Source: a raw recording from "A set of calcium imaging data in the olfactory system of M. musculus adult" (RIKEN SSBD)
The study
In vivo two-photon GCaMP imaging of the adult mouse olfactory system (sensory neuron cell bodies, their axon terminals in glomeruli, and mitral/tufted cells). The collection was made to compare activity during nasal airflow and during odors at several dilutions.

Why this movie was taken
It is a blank (no-odor) trial, inferred from the file name, in a concentration series whose other trials include octylamine and 'Pna' (probably phenethylamine). The mouse is living and tracheotomized, with artificial sniffing at one cycle per 0.6 s (inferred). GCaMP3 reports calcium in mitral/tufted cells, inferred to be dendrites in glomeruli. Both panels show the same 509 x 24 µm strip, 0.66 µm per pixel, enlarged 3x. Top: gray fluorescence, fixed contrast, lightly smoothed. Bottom: dF/F against the mean of 48-53 s, with 4 µm blur: black no change, red +30%, yellow +80%, white +150% or more, blue -25%, cyan -50%. There are 207 frames, 0.106 s apart, each the mean of 3 scans, covering 48.0-69.8 s of a 73 s recording. Stimulus and breathing times are not recorded; odor onset in the other trials is inferred at about 55 s. Motion and bleaching are uncorrected and the detector offset is not subtracted, so shifts and drift can alter dF/F.

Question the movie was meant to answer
Without odor, does the calcium signal in this strip change over time, and if so where, when and with what rhythm?

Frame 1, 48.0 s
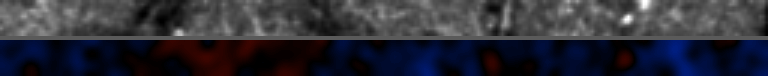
Mitral and tufted cells, the output neurons of the olfactory bulb, each send a primary dendrite into one glomerulus, where its tuft receives glutamate from sensory axons that share a single odorant receptor. Periglomerular and short-axon cells modulate that input with inhibition. Spikes and synaptic currents admit calcium into the tufts, and GCaMP3 reports it with a lag of tenths of a second, so rapid cycles are smoothed. Even clean air can drive this circuit, because many sensory neurons respond to airflow pressure as well as odorants, and bulbar networks are also spontaneously active. With sniffing imposed every 0.6 s and no odor, this trial asks what activity remains.

The strip is long enough to cross several glomeruli. Its fine-textured labelled neuropil is interrupted by dark gaps, probably vessels or glomerular borders, and a few compact bright profiles may be dendrites or small cell bodies. The tufts are unevenly active already: one stretch of about 110 µm, roughly bounded by two gaps, sits modestly above its own baseline mean, while most neighbours lie slightly below theirs. That confinement suggests one glomerulus, or two adjacent ones, in a higher-calcium phase. A single frame cannot show rhythm, and tissue movement could mimic the smaller isolated spots.

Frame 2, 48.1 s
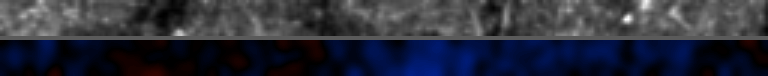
The tufts in the previously elevated stretch have fallen back to their baseline, with only weak patches left above it. Beyond the next gap the neuropil has dropped further below its own mean, to about -7% across mid-strip and -5% in the next stretch, while tufts at the far end are climbing back, from about -5% to -3%. If this is calcium, excitatory drive has eased in some glomeruli and begun to return in another, as mitral and tufted cells pass between input phases and pumps and exchangers clear calcium from the dendrites.

The speed does not rule that out. In heart muscle cells GCaMP3 fluorescence takes about 0.2 s to decay [PMC4630588], but these stretches change by only about 3% of their fluorescence in 0.1 s, and 'baseline' is an average of an active dendrite rather than its calcium-free level. Photon noise and slight tissue movement could still matter at this size, and two frames cannot tie the change to the 0.6 s sniff.

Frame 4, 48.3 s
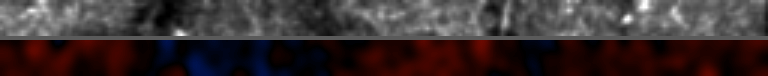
Different glomeruli now appear to be in different phases of activity. In the middle of the strip, the tufts that were furthest below their mean pass through baseline and reach about +6% some 0.2 s later, while tufts towards both ends had already risen a frame earlier. Meanwhile, the 110 µm stretch that began elevated fell in even steps to about -3% at 48.2 s and remains below its mean, already turning up slightly. A smooth fall over two intervals fits calcium clearance within one group of tufts.

In other work, mitral and tufted cells lock to the sniff at different phases even without odor [PMC7378796], set by the timing of their sensory input and by inhibition. Staggered airflow-driven input could probably produce this pattern. However, the rises average only about 2-6%, and the mid-strip fibres also change in appearance, so a slight focus shift may contribute. Half a sniff cycle cannot show rhythm.

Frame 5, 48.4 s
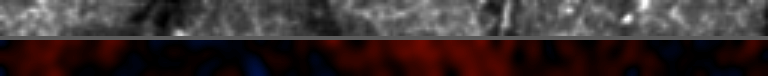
The mid-strip glomerular tufts are still gaining calcium: the stretch of just over 100 µm that had just crossed its baseline now stands more evenly and slightly further above it, at about +8% on average. The rise has built over successive frames and ends near the gaps on either side, which fits a shared input summing in the mitral and tufted dendrites of one or two glomeruli, with GCaMP3 lagging behind.

Its neighbour, the stretch that began elevated, has returned to its mean, leaving only small low patches. Its decline therefore reached a trough near 48.2 s, and it turned upward while mid-strip was still rising. That is what a delayed copy of the same cycle would do, but no full cycle has been seen. Tufts toward the far end have meanwhile slipped back to a mix around baseline, so the glomeruli remain out of step. The fine texture shifts slightly again, so movement may account for part of these small changes.

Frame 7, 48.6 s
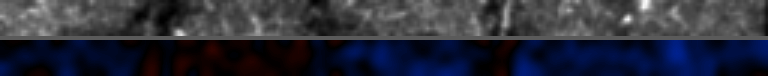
Mitral and tufted tufts across most of the strip have now left their higher-calcium phase, while those in the stretch that began elevated peak later. The far-end tufts fell below their mean first, with mid-strip tufts still near baseline; 0.1 s later mid-strip and the near end were low too. The roughly 110 µm stretch between two gaps reached about +4% at 48.5 s and is only now starting down.

That stretch has gone from high to trough and back to high in about 0.5-0.6 s, and its neighbours are again low, much as at the start. This is the first full cycle and is close to the inferred sniff period, so staggered airflow-driven input, shaped by local inhibition, is a reasonable guess. One cycle does not establish rhythm.

Staggered changes argue against a uniform brightness artifact. Mid-strip tufts went from about +8% to -5% in 0.2 s, which GCaMP3 can follow if the tufts hold calcium well above its floor throughout the cycle. Tissue pulsation that tilts or shifts the focal plane could still contribute.

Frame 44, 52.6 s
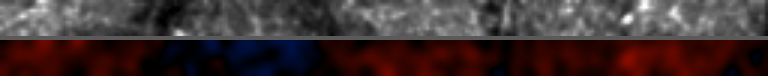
The glomerular tufts are still cycling around the same baseline four seconds later, with peak-to-trough swings of about 7-16% and no lasting rise or loss of calcium. The cycle has repeated throughout at one per 0.60 s in every labelled stretch, which matches the inferred sniff and settles that this is a rhythm. Most tufts now sit in their high phase while the 110 µm stretch is low. That stretch peaks about 0.2 s after the near end in each cycle, a delay of a third of a cycle rather than true opposition.

The far-end tufts again fall and recover first, and mid-strip tufts follow. I treated everything beyond the second gap as one far-end group, but about 80 µm next to that gap stays high for roughly 0.1 s longer, suggesting a separate glomerulus.

Airflow-driven sensory input with glomerulus-specific delays could probably produce this order. The dark neuropil-free gap near the first stretch hardly cycles, and the tissue slips sideways by only about 0.1 µm, so lateral motion is a poor rival. A small breathing-linked focus shift, possible even with a tracheotomy, is harder to exclude.

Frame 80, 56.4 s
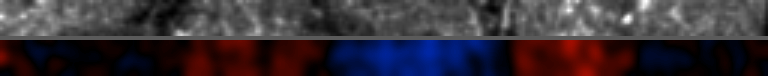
Two neighbouring glomeruli have shifted their mean calcium level in opposite directions while the sniff-rate cycle continues on top. Mid-strip mitral and tufted tufts, already slipping from about 54.4 s, drop sharply at about 55.3 s and then stay below their mean throughout each cycle, averaging -9% with a trough near -13%. Their swing also shrinks. The far-end tufts give one large cycle of about +15% at 55.4 s. The 80 µm stretch, which had already risen to about +13% at 53.8 s and held a brief bright spot at 54.2 s, climbs to about +23% at 56.2 s. The 110 µm stretch and the near end still swing near their old baseline.

Opposite shifts meeting sharply at a gap support separate glomeruli and argue against bleaching or lateral movement. The timing argues against chance: in octylamine and 'Pna' trials on this strip, the mid-strip glomerulus is suppressed from the same moment, about twice as deeply, and octylamine excites the far-end and 80 µm glomeruli strongly. A valve-linked airflow change or a trace of odor is therefore the likeliest trigger. Probably inhibition or lost sensory drive quiets mid-strip.

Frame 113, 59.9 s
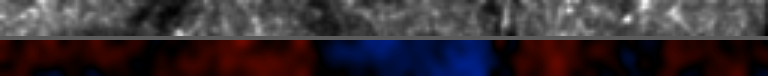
The two neighbouring glomeruli have come apart: one has lost most of its calcium gain, while the other remains suppressed. Mitral and tufted tufts in the 80 µm stretch peaked near +23% on successive cycles until 57.4 s, then weakened cycle by cycle and no longer stay elevated throughout. They still rise to about +12% near 59.1 s but sink slightly below their mean by 59.5 s before recovering. The mid-strip tufts eased briefly to about their mean at one peak, 58.0 s, then sank again and stay low at every phase, from roughly -15% at 59.4-59.5 s to about -5% at 59.8 s.

That surviving swing suggests sniff-timed input still reaches the suppressed glomerulus, but it is only about 60% of its earlier size, so mean level and sniff-timed drive have fallen together. Probably its sensory drive has fallen, or periglomerular inhibition persists. Because suppression outlasts the neighbour's gain, a direct link between the opposite shifts is weaker, although inhibition can outlast its trigger. The other glomeruli keep their full swing, so a general loss of airflow is unlikely.

Elsewhere the rhythm is intact: both ends dip near 59.4 s and rebound, the 80 µm stretch follows about 0.1 s later, and the 110 µm stretch again lags.

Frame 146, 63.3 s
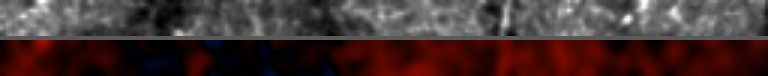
The mid-strip glomerulus has been released from suppression. Its mitral and tufted tufts stayed low through each cycle until about 61.4 s, then recovered within about one sniff, with a peak near +5% at 61.6 s. They still sink to about -11% at 63.0 s, less deeply than the -15% of the suppressed period, but climb past their mean by 63.3 s to about +9% at 63.4 s. Both changes occurred together: the cycle-averaged calcium level rose from about -10% to near baseline, and the sniff-timed swing returned to its original size. Returning airflow-driven input or weakening inhibition could probably produce this. The abrupt end, about 6 s after an abrupt start, looks like an external event ending; mid-strip suppression also begins to lift near this time in most odor trials on the strip.

The 80 µm neighbour stays above its mean for most of the cycle, from about +11% at 62.7 s to near baseline at 63.0-63.1 s. With both now active, reciprocal inhibition between them looks less likely. A straight bright process in the gap between them, probably a dendrite, brightens too, reaching about +18% at 62.8 s.

The 110 µm stretch still lags, slightly high when the others are lowest and low at 63.2-63.3 s.

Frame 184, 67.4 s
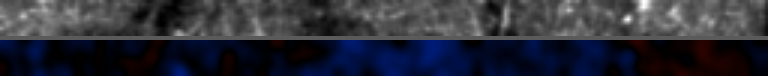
The mid-strip glomerulus is losing calcium again, but slowly, while its 110 µm neighbour swings slightly higher. Mid-strip mitral and tufted tufts kept peaks of about +7 to +10% until 65.2 s, then peaked lower each cycle, reaching only about +2% at 66.9 s before sinking to about -10% by 67.3 s. The swing itself has hardly shrunk, so this is a downward drift of the mean by about 4%, unlike the abrupt suppression that ended near 61.4 s. The 110 µm stretch reaches about +10% at 65.9 s and +9% at 67.1 s as mid-strip falls.

The sniff-rate order persists: the 80 µm stretch peaks near +14% at 66.3 s and +11% at 67.0 s before dipping below its mean, and the far-end tufts recover first, by 67.4 s. The 110 µm stretch still peaks about 0.2 s after most others, so a later sensory input, or release from inhibition, probably explains its delay.

Fluctuating sensory drive or local inhibition could cause the slow mid-strip decline, but so could bleaching or slow focus drift, since both ends also slip by 1-2%.

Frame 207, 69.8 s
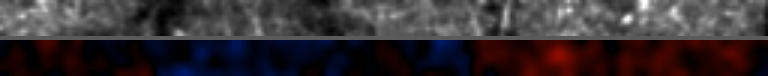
The glomeruli are still passing activity along in the same order at the end of the record, but drive varies from cycle to cycle. Mitral and tufted tufts at both ends rise first, by 69.3 s. The 110 µm stretch peaks near +7% at 69.5 s, while mid-strip sinks to about -10% by 69.6-69.7 s. By 69.8 s the ends are high again, roughly one sniff period later. The 110 µm stretch keeps the same delay of about 0.2 s that it has had all along, whatever its neighbours' mean level, so its timing is a stable property of that glomerulus.

The 80 µm stretch reaches about +8% at 69.8 s, with patches near +18%, after only about +4% one cycle earlier, whereas mid-strip is just returning to its mean. Probably airflow-driven input reaches all of them, while local inhibition or weaker sensory drive keeps mid-strip low. Breathing-linked focus movement could still supply part of the shared rhythm. In this nominal blank, then, the signal changes at the sniff rate throughout, with one abrupt glomerulus-specific episode from about 55.3 to 61.4 s and slower drifts after it.

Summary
Sensory axons excite mitral and tufted dendrites in each glomerulus, local interneurons shape that drive, and GCaMP3 reports the resulting calcium with some lag. In this nominal blank, the tufts stayed active and cycled once per 0.60 s throughout, with peak-to-trough swings of about 6-16% averaged over a glomerulus. Timing was stable: far-end tufts led, the near end, mid-strip and the 80 µm stretch followed within about 0.1 s, and the 110 µm stretch peaked about 0.2 s after the near end.

Mid-strip began to slip near 54.4 s, fell sharply at about 55.3 s and averaged -9 to -10% until about 61.4 s, with its swing cut to about 60%. The far end gave one large cycle at 55.4 s, and the 80 µm stretch peaked near +23% from 56.2 to 57.4 s before fading. Mean and swing in mid-strip then recovered together, with peaks of +7 to +10% at 63.4-65.2 s. Afterwards its mean drifted down by about 4% while its swing stayed full.

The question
Largely answered. The signal changes across all the labelled stretches at 0.60 s per cycle, matching the inferred sniff, with a fixed delay in the 110 µm stretch. A slower change is confined mainly to mid-strip (low from about 55.3 to 61.4 s) and the 80 µm stretch (high for about 3 s from 55.6 s, with a smaller rise already at 53.8 s).

The slower change is probably not spontaneous. In four odor trials on the same strip, octylamine and 'Pna', the mid-strip glomerulus is suppressed from the same moment, about twice as deeply. This blank therefore probably contains a valve-linked event. Whether that event is a flow change or residual odor is not settled, and the blank label is only inferred.

A neural origin of the rhythm is likely but not proven. Sniff times are unrecorded, and the animal's own breathing could have a similar period. Lateral movement is only about 0.1 µm, a dark gap hardly cycles, and glomeruli keep different phases, all against simple motion. Small axial focus movement remains possible. The falls are small enough to be within reach of GCaMP3.

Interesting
1. Mid-strip suppression starts with the odor trials' suppression and lasts about 6 s. Both odors share it, which favors a flow change or a loss of air-driven input; the far-end and 80 µm rises fall on the glomeruli that octylamine excites strongly, which favors a trace of odor. Clean-air inhalation alone can suppress some mitral and tufted cells [PMC6597857]. I am confident of the drop and its timing, not its cause. Repeated blanks with flow and valve records, sham switching and a fresh odor line would separate these.

2. The 110 µm stretch peaks about 0.2 s late in every part of the record. Glomeruli may receive airflow-driven input at different delays, or interneurons may delay this one. I am confident of the lag, moderately sure of a neural origin. Changing the sniff rate independently of breathing, and imaging sensory terminals alongside the tufts, would test it.

3. In the suppressed glomerulus the mean and the sniff-timed swing fell and recovered together, and in the odor trials, where suppression is deeper, the swing shrinks further. That fits one graded loss of drive, or inhibition that scales it, but the later drift lowered the mean without shrinking the swing. Confidence is moderate. Stopping nasal airflow during suppression, then blocking local GABA receptors, would show whether input persists and whether inhibition lowers the mean.

